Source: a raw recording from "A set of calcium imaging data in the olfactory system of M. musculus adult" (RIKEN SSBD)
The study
Two-photon GCaMP imaging in living adult mice of olfactory sensory neurons and of mitral/tufted cell dendrites in olfactory bulb glomeruli, under controlled nasal airflow and odor presentation. Series vary airflow rate, odor, odor dilution, and periodic versus continuous airflow; each movie is one trial.

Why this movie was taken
It is one trial of a guaiacol series (1:1000, dilution inferred from the file name) in a tracheotomized mouse with artificial sniffing, one cycle per 0.6 s (inferred). GCaMP3 (brighter when calcium rises) is in mitral/tufted cells (dendrites in glomeruli, inferred). Both panels show the same 509 x 509 µm field, 1.99 µm per pixel. Left: fluorescence, gray. Right: dF/F against the mean of 48-53 s; black no change, red +30%, yellow +80%, white +150% or more, blue -25%, cyan -50%. 88 frames, 0.429 s apart, 39.9 to 77.3 s of an 81 s recording. Odor times are not recorded; onset near 55 s is inferred from other sampled trials. Frames are a 3-frame running mean, without motion or bleaching correction; sniffs are not resolved, and flicker or banding may be aliasing.

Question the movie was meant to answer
Does calcium in this field change around the odor presentation, and if so where, when, in which direction and for how long?

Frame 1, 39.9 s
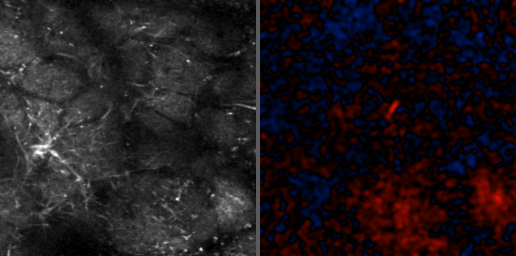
The field is the glomerular layer of the olfactory bulb, where mitral and tufted cells spread their apical dendrites into round tufts of neuropil. Each glomerulus normally collects axons from sensory neurons expressing one odorant receptor. Those axons release glutamate onto the tufts, while periglomerular and short-axon cells shape the response through inhibition. GCaMP3 therefore reports calcium entering the dendrites through synaptic receptors and voltage-gated channels. Tracheotomy separates breathing from nasal airflow, so the artificial sniff sets when guaiacol will reach the epithelium, and the trial asks which glomeruli it excites or suppresses.

At present the network is in its pre-odor state, with the tufts visible as faintly fluorescent rounded territories separated by darker gaps, probably unlabelled periglomerular somata and vessels. One intensely labelled set of branches radiates from a node, probably thick dendrites with high expression; brightness alone does not make them active. Calcium is not uniform: a broad dendritic territory and a compact, bright glomerulus beside it sit modestly above their later 48–53 s reference, as does one short process. Spontaneous or airflow-driven input could explain this, since sensory neurons are known to respond to airflow itself, but slow drift or bleaching is also possible. Elsewhere, small patchy deviations are mostly noise.

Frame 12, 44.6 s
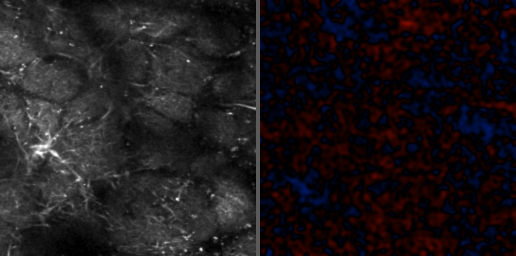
The dendrites have settled close to their resting calcium, still with no sign of an odor response. The broad territory and its compact neighbouring glomerulus lost most of their excess within about a second, then kept only a faint remainder until about 42.9 s. The compact glomerulus fell slightly below reference at 43.8 s and is near it now. The short process also returned to background quickly.

A fast, local fall with such wavering argues against the bleaching suggested earlier, which should be slow and shared by the field. More probably, input to these tufts was briefly stronger and GCaMP3 followed the calcium as it was cleared, though sniff-locked activity sampled out of step could look similar.

Another glomerulus was slightly raised at 42.5 s and is slightly low now. Such weak, unsynchronized wavering is the baseline that a guaiacol response must exceed; it is too small to call excitation or inhibition.

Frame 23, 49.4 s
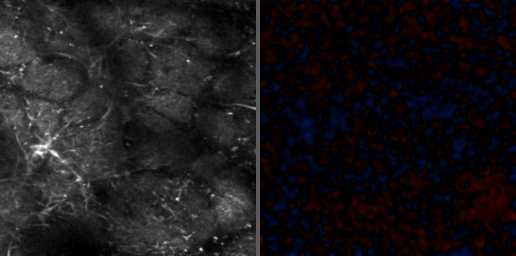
Individual glomeruli are still rising and falling independently around rest, with no sign of a guaiacol response. The small tuft of branches on one side of the bright dendritic node gained a little calcium from about 45.1 s, stayed near +5% until 46.8 s, and was back at rest by 48.1 s. Another glomerulus was raised at 45.5 s, slightly low from 46.8 to 48.9 s, and is near reference now. The bright, compact glomerulus beside the broad dendritic territory is slightly up again, by about +4–5%.

These weak changes partly follow glomerular outlines and last about a second or more, so some probably reflect shared drive to dendrites in one glomerulus, such as bursts of sensory input or external tufted cell activity, with local inhibition helping to end them. Their different timing argues against one common drive. Aliased sniffing or slight movement remains possible, especially for the thin process that was raised from 44.2 to 46.8 s and then faded. The flatter map is partly expected inside the reference window.

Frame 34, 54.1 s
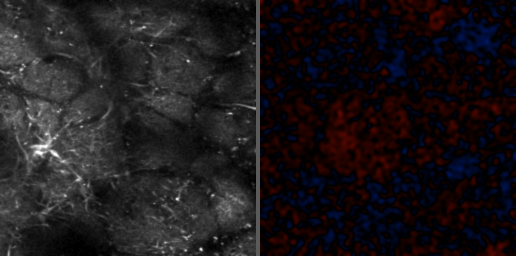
Calcium is starting to climb in the broad tuft that spreads from the bright dendritic node. These dendrites were slightly low at 51.1 s, faintly raised from about 52.4 s and clearer by 53.2 s, and they now form the strongest gain in the field, extending weakly into the dim neuropil across the neighbouring gap. The rise is only about +5%. More excitatory input to these dendrites could produce it, but the smaller tuft on the node's other side swung by as much spontaneously at 45–47 s, and this rise begins before the inferred odor onset. Since that onset is uncertain, it could be an early guaiacol response or another baseline swing; persistence will decide.

Elsewhere the independent wavering continues. The compact bright glomerulus lost its small excess by 51.1 s and dipped to about −5% around 52.8–53.2 s before returning near reference. A small glomerulus peaked at 52.4 s and is now partly below reference, while a dim territory that was up at 50.2 s has stayed slightly low since 51.9 s. With odor timing unknown, these decreases cannot be called odor-evoked inhibition.

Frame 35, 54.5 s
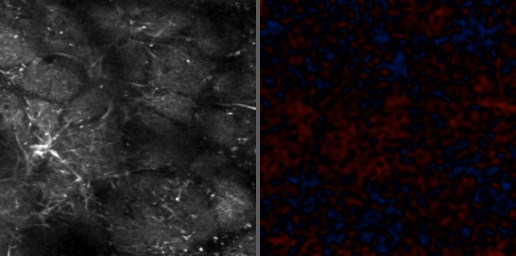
The calcium gain beside the bright dendritic node has not grown into a clear glomerular response. The tuft territory that led at 54.1 s has lost some of its peak. A weak excess remains there and in the dim neuropil across the gap, and it is now a little more evident around the dendrites on the node's other side. An excitatory volley confined to one glomerulus would be expected to keep building within its outline, so this looks more like another baseline swing, or weak drive shared by neighbouring tufts. Because each frame averages about 1.3 s, the start of an odor response could still be diluted here.

The dim territory that had been low since 51.9 s is returning toward reference, which argues against sustained inhibition. The thin process at the field's edge is slightly raised again, possibly from small movement. Guaiacol has not yet produced a change clearly larger than the spontaneous wavering.

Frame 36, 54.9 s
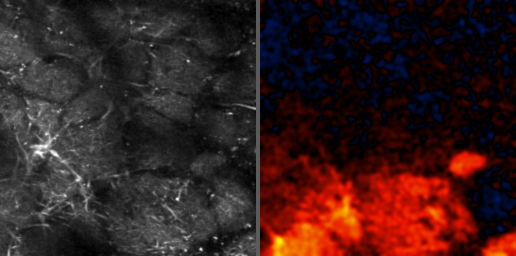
Guaiacol has probably reached the epithelium, and several glomeruli are now strongly excited. Within one frame, calcium rises by about +25% across the broad dendritic territory, about +35% in a small, faint oval glomerulus, and about +40% in the dendrites below the bright node and in the dim neuropil at the field's edge beneath them, where a few spots near +80%. A tuft cut off by the field's edge beyond the compact glomerulus joins them. This speed and the shared onset suggest synchronous glutamate release from sensory axons, driving calcium into the tufts, with external tufted cells possibly amplifying it.

The drive is selective: the compact glomerulus, though it lies between responding tufts, does not join. Its small dip, about −3%, is within its baseline wavering, so it is not yet evidence of inhibition. The tuft that led at 54.1 s is near rest, supporting a baseline swing there.

Quiet glomeruli farther from this group are not yet proven unresponsive, because a line-by-line scan could have passed them before onset. Frame averaging probably also understates the rise, perhaps threefold.

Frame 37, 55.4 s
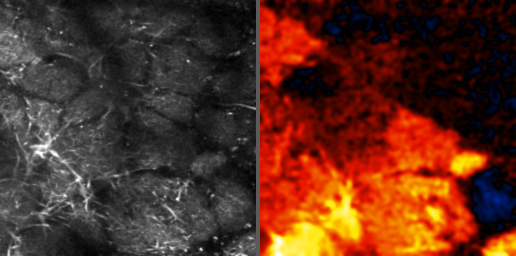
Guaiacol now drives a larger but still selective set of glomeruli, with mitral/tufted dendritic calcium high across the tufts recruited at 54.9 s. The broad territory averages nearly +50%, the small oval glomerulus about +70%, and the lower dendrites and dim edge neuropil about +70–80%, with spots above +100%. This near doubling could come largely from the running mean taking in more post-onset frames, so true rise speed is uncertain.

Two more territories join at about +30%: the dim glomerulus between the broad territory and the small oval, and a tuft at the field's far corner beyond the bright node. Their apparent lateness fits the line-scan explanation, so it does not show slower recruitment.

The large glomerulus bordering the corner tuft stays near reference, consistent with receptor-specific sensory input. The compact glomerulus falls to about −8%, now beyond its usual wavering, which makes odor-evoked suppression more likely, probably through periglomerular or short-axon inhibition, though reduced sensory drive could contribute. A weak rise between active glomeruli may be sparse dendritic activity or out-of-focus signal.

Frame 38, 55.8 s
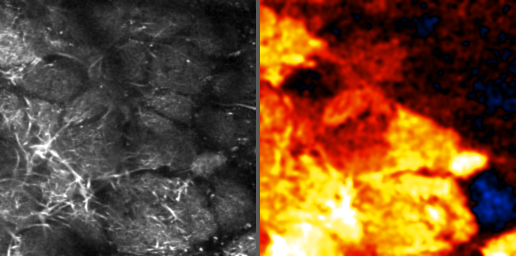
Guaiacol's excitation is deepening and recruiting another glomerulus. Mitral/tufted dendrites below the bright node, the dim edge neuropil and the small oval glomerulus now reach or approach +150%, while the broad territory and corner tuft are near +80%. Continued sensory drive could add calcium faster than it is cleared, although the running mean filling with post-onset frames explains part of this climb.

An elongated glomerulus beside the node's upper dendrites rises from roughly +10% to +40%, with its outer neuropil leading its core. It lies between territories already active at 55.4 s, so scan timing cannot easily explain its lag. Weaker-affinity receptors needing more odor, or slower local circuitry, probably could. Part of the weak rise noted earlier thus resolves into a glomerular response.

The large glomerulus bordering the corner tuft stays near reference despite excited neighbours, so spillover is limited and odor drive remains selective. The compact glomerulus holds its decrease, supporting sustained suppression.

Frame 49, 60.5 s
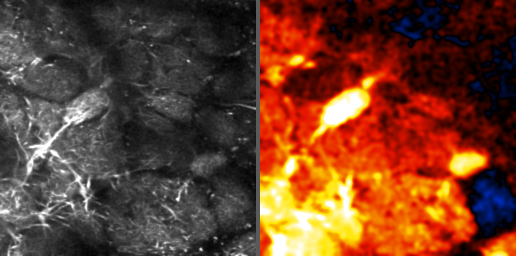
The elongated glomerulus beside the node turns from a late, weak responder into one of the strongest: its tuft averages about +120% by 56.7 s, exceeds the top of the scale in its core by 57.5 s and stays near there. The shaft joining it to the bright node and a small body at its other end, perhaps a stalk or juxtaglomerular soma, brighten with it. Calcium thus probably enters along the mitral/tufted primary dendrite as it fires. This late, steep, sustained rise resembles the long-lasting mitral cell depolarizations seen in bulb slices, where tufted cell dendrites supply prolonged glutamatergic excitation within the glomerulus (PMC12044044), and makes weak receptor affinity alone a less convincing explanation.

Other glomeruli already decline: the dim one beside the small oval falls from nearly +90% at 56.2 s to about +35% by 58.8 s, and the broad territory and corner tuft also drop. The small oval and lower dendrites ease too but remain above +100%, so receptor adaptation or inhibition probably differs among glomeruli. A small territory above the fading dim glomerulus gains weakly, to about +25–30%. The compact glomerulus remains near −10%, so its suppression outlasts its neighbours' peak.

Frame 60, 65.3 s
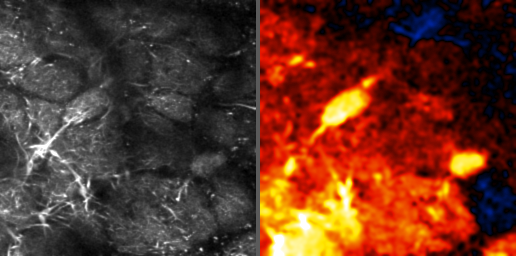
Guaiacol drive probably continues, but the response is now adapting at different rates among glomeruli. The small oval glomerulus levels off near +85–90%, whereas the elongated one slips gradually from about +140% to +95%, with its node-facing end staying high longest. The broad territory drifts to about +40%, and the lower dendrites and edge neuropil decline slowly to about +90–100%. GCaMP3 normally decays within a second or two of input ending, so this gradual decline, with no shared drop, fits receptor adaptation or growing inhibition better than odor removal, although persistent dendritic firing could outlast the odor. In anesthetized mice, glomeruli habituated by 30 s of odor still responded fully to nerve stimulation, which points to adaptation in the epithelium rather than synaptic depression (PMC4585128).

The elongated glomerulus's shaft and small body stay raised with its tuft, supporting continued activity in linked cells. The large glomerulus bordering the corner tuft, near reference at onset, has climbed slowly to about +20%; late weak drive or out-of-focus signal could explain it. The compact glomerulus's decrease becomes patchier and weaker, from about −9% early in the response to −5%, so its suppression may be easing. A group of branched processes far from the active tufts deepens its decrease modestly, to about −9%, possibly through inhibition, though drift is also possible.

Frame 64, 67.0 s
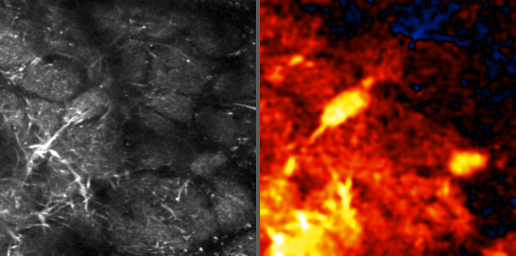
The guaiacol drive has probably just ended, or dropped sharply, about 12 s after calcium first rose. Until 66.6 s the pattern largely held, apart from the small, weakly raised territory above the dim glomerulus, which faded by about 66.1 s. Then, within one frame, the broad territory fell from about +37% to +27%, the lower dendrites and edge neuropil weakened, and the small oval dimmed slightly. At the same moment, the compact glomerulus lost its remaining decrease of about −6% and reached reference.

Excitation and suppression ending together point to loss of common sensory input, unlike the earlier, staggered adaptation. Release from lateral inhibition would explain the compact glomerulus's recovery; because the running mean still includes earlier frames, it may even be rebounding.

The elongated glomerulus and its shaft barely change. Line-scan timing, slow calcium clearance or self-sustained dendritic firing could explain that. The far processes remain low, which favours drift or a slower effect there.

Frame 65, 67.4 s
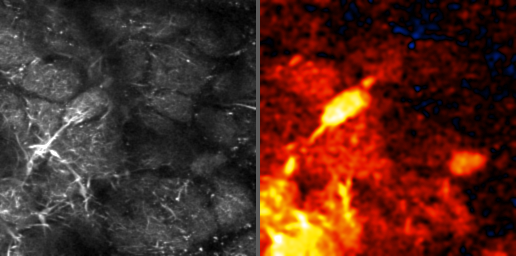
Loss of guaiacol drive now shows across the field, while the elongated glomerulus keeps its calcium. The small oval glomerulus falls from about +75% to +50%, the lower dendrites from about +75% to +55%, the corner tuft and its bright processes dim, and the broad territory loses more. Because tufts on both sides of the elongated glomerulus have dropped, line-scan timing no longer explains its persistence. Its calcium is even slightly higher, rising from about +87% to +96%, and its shaft and small end body stay raised, so slow clearance alone also fits poorly. Continued firing, with dendrites exciting one another after sensory input falls, is more likely. The edge neuropil also remains high but is weakening around its core.

The large glomerulus bordering the corner tuft, which had been creeping up during the odor, instead gains further to about +30%, filling its outline as its surroundings fade. That makes out-of-focus signal less likely and suggests release from lateral inhibition, or an off-response. The far processes' decrease shrinks at the same time, so odor-linked inhibition now looks more plausible there than the drift I favoured.

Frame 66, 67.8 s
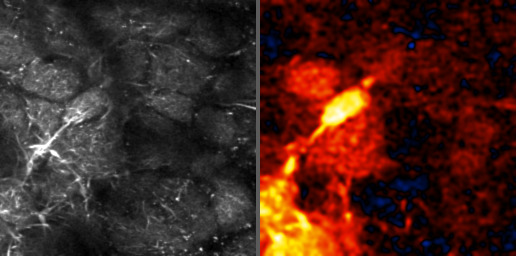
Guaiacol's sensory drive now looks withdrawn from much of the map. The small oval glomerulus falls from about +50% to +15%, the lower dendrites from about +55% to +20%, and the corner tuft reaches reference. The broad territory is nearly back to rest, with a node-facing patch just below reference, about −5% to −8%, while a few thin processes there stay raised. The three-frame mean spreads any abrupt drop over about three frames, so the staged decline since 67.0 s was probably one fast fall with quick calcium clearance. The small undershoot could reflect lingering inhibition or reduced baseline input; bleaching would be more uniform.

The elongated glomerulus with its shaft and small body, the edge neuropil and the tuft beside the node keep most of their calcium. All share the same indicator, so continued firing in these circuits remains the likelier reason, with slower odor loss from their receptors an alternative. The large glomerulus bordering the corner tuft peaks at about +33%, and the compact glomerulus has moved above reference to about +5%. The former's sharper outline supports rebound or an off-response over out-of-focus signal.

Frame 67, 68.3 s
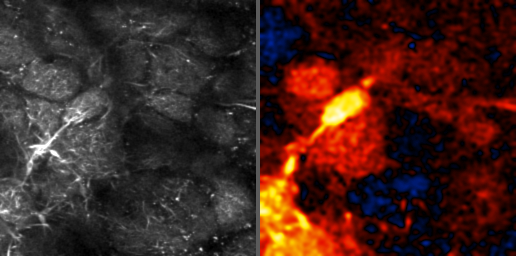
Calcium is sinking slightly below its pre-odor level in some tufts that lost guaiacol drive, while glomeruli that were suppressed or quiet now rise. The corner tuft falls to about −5% across its outline, and the broad territory's node-facing patch deepens to about −10%; the dim glomerulus is only patchily low. The compact glomerulus, suppressed during the odor, rebounds to about +10%, and a dim, previously near-silent glomerulus near the thin edge process gains a similar amount. In awake mice, mitral/tufted activity after odor offset is also inverted relative to the odor response, a pattern its authors attribute to release of odor-evoked inhibition (PMC13066794). Adapted sensory neurons, dendritic afterhyperpolarization or lingering inhibition could cause the undershoots; their territory-by-territory pattern argues against bleaching.

The elongated glomerulus, its shaft and its small body barely change. The running mean should by now contain mostly or only frames from after the drop, so averaging can no longer explain their persistence, and self-sustained firing remains the best guess. The tuft beside the node and the large glomerulus also hold steady. The edge neuropil weakens toward the broad territory, and thin branches linking it to the node tuft lose much of their calcium, so this activity is shrinking from its margin.

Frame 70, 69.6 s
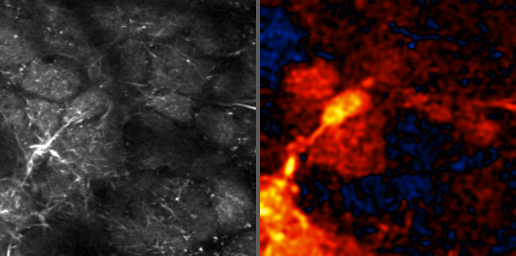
The persistent activity in the elongated glomerulus is now winding down. Its tuft falls steadily from about +90% to +57%, fading first at the end away from the node, while its shaft and small end body weaken with it. GCaMP3 clearance alone should be faster, as the small oval's fall showed, so the linked mitral/tufted dendrites are probably still firing but at a falling rate, as mutual excitation runs down or inhibition builds. Slow odor loss from this glomerulus's receptors would also fit. The broad tuft between it and the undershooting territories eases from about +28% to +20%, whereas the edge neuropil keeps a high core but loses about a fifth of its signal.

The compact glomerulus's rebound peaked near +14% at 68.7 s and has faded to about +6%, so it was clear but brief. The large glomerulus is also past its peak, down from about +32% to +25%, while the dim glomerulus near the thin edge process still holds about +14%. Such transient gains fit release from odor-evoked inhibition. The undershoot continues to spread weakly into the dim glomerulus and small oval, although the broad territory's deepest patch is becoming shallower. Slowly recovering sensory neurons or lingering inhibition could explain this.

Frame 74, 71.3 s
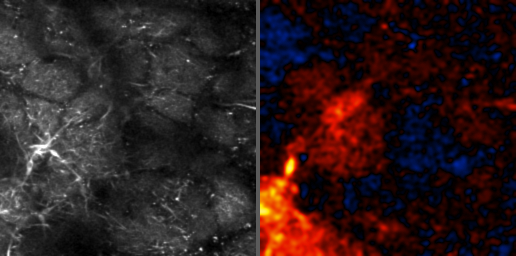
The elongated glomerulus's activity keeps running down. Its tuft drops from about +57% to +26%, close to the same fractional rate as before, while its shaft fades almost to its surroundings and its small end body nearly disappears by 71.3 s. Calcium now falls by two thirds in about 2–2.5 s, several times slower than in the small oval, so the linked mitral/tufted dendrites probably still fire at a declining rate, leaving calcium brightest in the tuft's core. Waning mutual excitation or growing inhibition could explain it. Tufted cell dendrites drive mitral cell bursts of about 1.5 s in slices (PMC12044044), so a tail this long would need repeated or mutual drive.

The edge neuropil declines more slowly, from about +46% to +36% on average, and the short, bright process leading to it from the node loses little, so persistence is set glomerulus by glomerulus. Slow odor loss from their receptors remains an alternative.

The large glomerulus falls from about +25% to +9%, and the dim glomerulus near the thin edge process from about +14% to +5%, so these post-odor gains last only several seconds. The broad tuft also eases. Suppression in the broad territory is breaking up, suggesting recovery, but the corner tuft and small oval stay near −6 to −7% and the dim glomerulus is slightly below reference.

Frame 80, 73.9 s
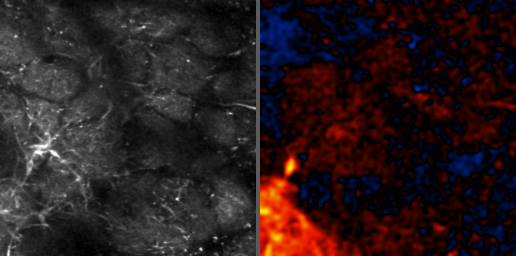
The elongated glomerulus has almost finished its prolonged response, about 7 s after guaiacol drive fell. Its tuft slips from about +26% to +7%, shrinking to a few small spots, and the broad tuft next to it fades in parallel from about +14% to +7%. This tail takes over 2 s, whereas the small oval glomerulus lost most of its calcium in about one, so firing probably tapered off rather than stopping abruptly.

The edge neuropil and its short process stay well above rest: the neuropil has levelled off near +35%, and the process eases from about +80% to +58%. Their dendrites probably still receive input or excite one another, though odor lingering at their receptors is not excluded.

The dim glomerulus returns to reference, so its slight undershoot was temporary. The small oval and corner tuft remain at about −7%, and the broad territory keeps a shallow, patchy decrease near the node although its average is at or just above reference. Recovery from inhibition or sensory adaptation thus seems to differ between glomeruli.

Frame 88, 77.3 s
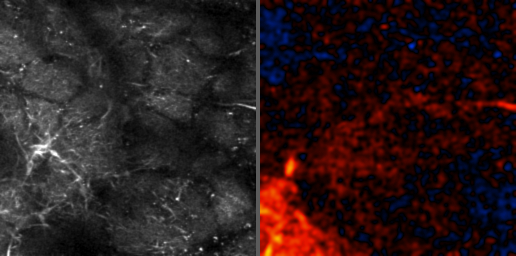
Most of the bulb has returned to its resting, wavering state, but the edge neuropil still carries guaiacol's aftereffect more than 10 s after drive fell. Its calcium eases only slightly, from about +35% to +30% on average with a few spots near +65%, and its short process dims with it. Clearance of GCaMP3-bound calcium alone would be faster, so continued input or mutual dendritic excitation probably persists there, with odor lingering at its receptors still possible.

The broad tuft adjoining the bright node regains about +10% within its outline at 75.2–75.6 s, then becomes more diffuse. A similar weak swing occurred there before odor, so spontaneous input is likelier than a second response.

The broad territory's patchy decrease disappears by 76.9 s. The small oval, still near −8% at 75.2 s, recovers to about −2% by 77.3 s, supporting temporary inhibition or sensory adaptation that takes about 10 s to lift. The corner tuft remains slightly low, near −4%. The thin process at the field's edge brightens again, possibly from movement. No full return to baseline is seen before the movie ends.

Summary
Sensory axons drive mitral/tufted dendrites glomerulus by glomerulus, local inhibition shapes the output, and GCaMP3 reports dendritic calcium. From 39.9 to 54.5 s, the tufts wavered weakly and independently around rest. At 54.9 s, probably as guaiacol reached the epithelium, calcium jumped in the broad territory, lower dendrites, edge neuropil and small oval glomerulus, and more tufts joined by 55.8 s. The elongated glomerulus rose late, exceeding +150% in its core by 57.5 s, while the compact glomerulus fell to about −10%.

Responses then adapted at different rates until about 67.0 s, when excitation in several glomeruli and the compact glomerulus's suppression ended almost together, probably because sensory drive dropped. The corner tuft and small oval then undershot by about 5–8%, and a patch of the broad territory by about 10%. The large glomerulus, which had crept up to about +20% during the odor, peaked at +33% at 67.8 s; the compact glomerulus and a nearly silent one each rebounded to about +14% at 68.7–69.5 s. The elongated glomerulus stayed high until about 68 s, then decayed with a time constant near 2.4 s. The edge neuropil levelled off and was still about +30% at 77.3 s. Sustained firing, inhibition and sensory adaptation are inferred, not measured.

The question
Yes: calcium changes strongly upward in many glomeruli and modestly downward in a few. Increases begin at 54.9 s in selected glomeruli, peak mostly at 56.2–58.4 s and last about 12 s in the broad territory, small oval and corner tuft, about 19 s in the elongated glomerulus, and more than 22 s in the edge neuropil. The compact glomerulus is suppressed until about 67.0 s. Small undershoots and brief rebounds follow. The 54.5, 54.9, 65.3, 67.0, 68.3 and 77.3 s frames show this best.

Place and direction are clear, but the answer is partial: odor times are unrecorded, three-frame averaging blurs onset, percentages are lowered where the tissue is dim because detector offset is not subtracted, recovery is incomplete, and one trial without a blank cannot prove that guaiacol caused every change.

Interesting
1. The elongated glomerulus starts late, climbs over more than a second while its neighbours jump at once, and outlasts most of them, together with its shaft. This could be self-sustained dendritic excitation; slow odor clearance from its receptors is the rival. Confidence is moderate. Imaging its sensory axons alongside its mitral/tufted dendrites, or stimulating those axons optically for a fixed time, would separate them.

2. The compact glomerulus is suppressed while others are excited and rises above rest after drive falls, as do two weakly driven or quiet glomeruli. Lateral inhibition and its release could explain this, and inverted post-odor activity is known in mouse glomeruli (PMC13066794), though reduced airflow-driven input remains possible. Confidence is moderate for suppression, low to moderate for rebound. Repeated trials with blanks, then silencing short-axon or periglomerular cells, would test this.

3. Undershoot varies: the corner tuft stays low to 77.3 s, the small oval recovers only after about 76 s, the dim glomerulus is back near 73.9 s, and the elongated one shows no clear dip. Sensory adaptation or inhibition may differ between glomeruli. Confidence is low to moderate, as these dips are small. Glutamate imaging, varied odor durations and longer recordings would help.

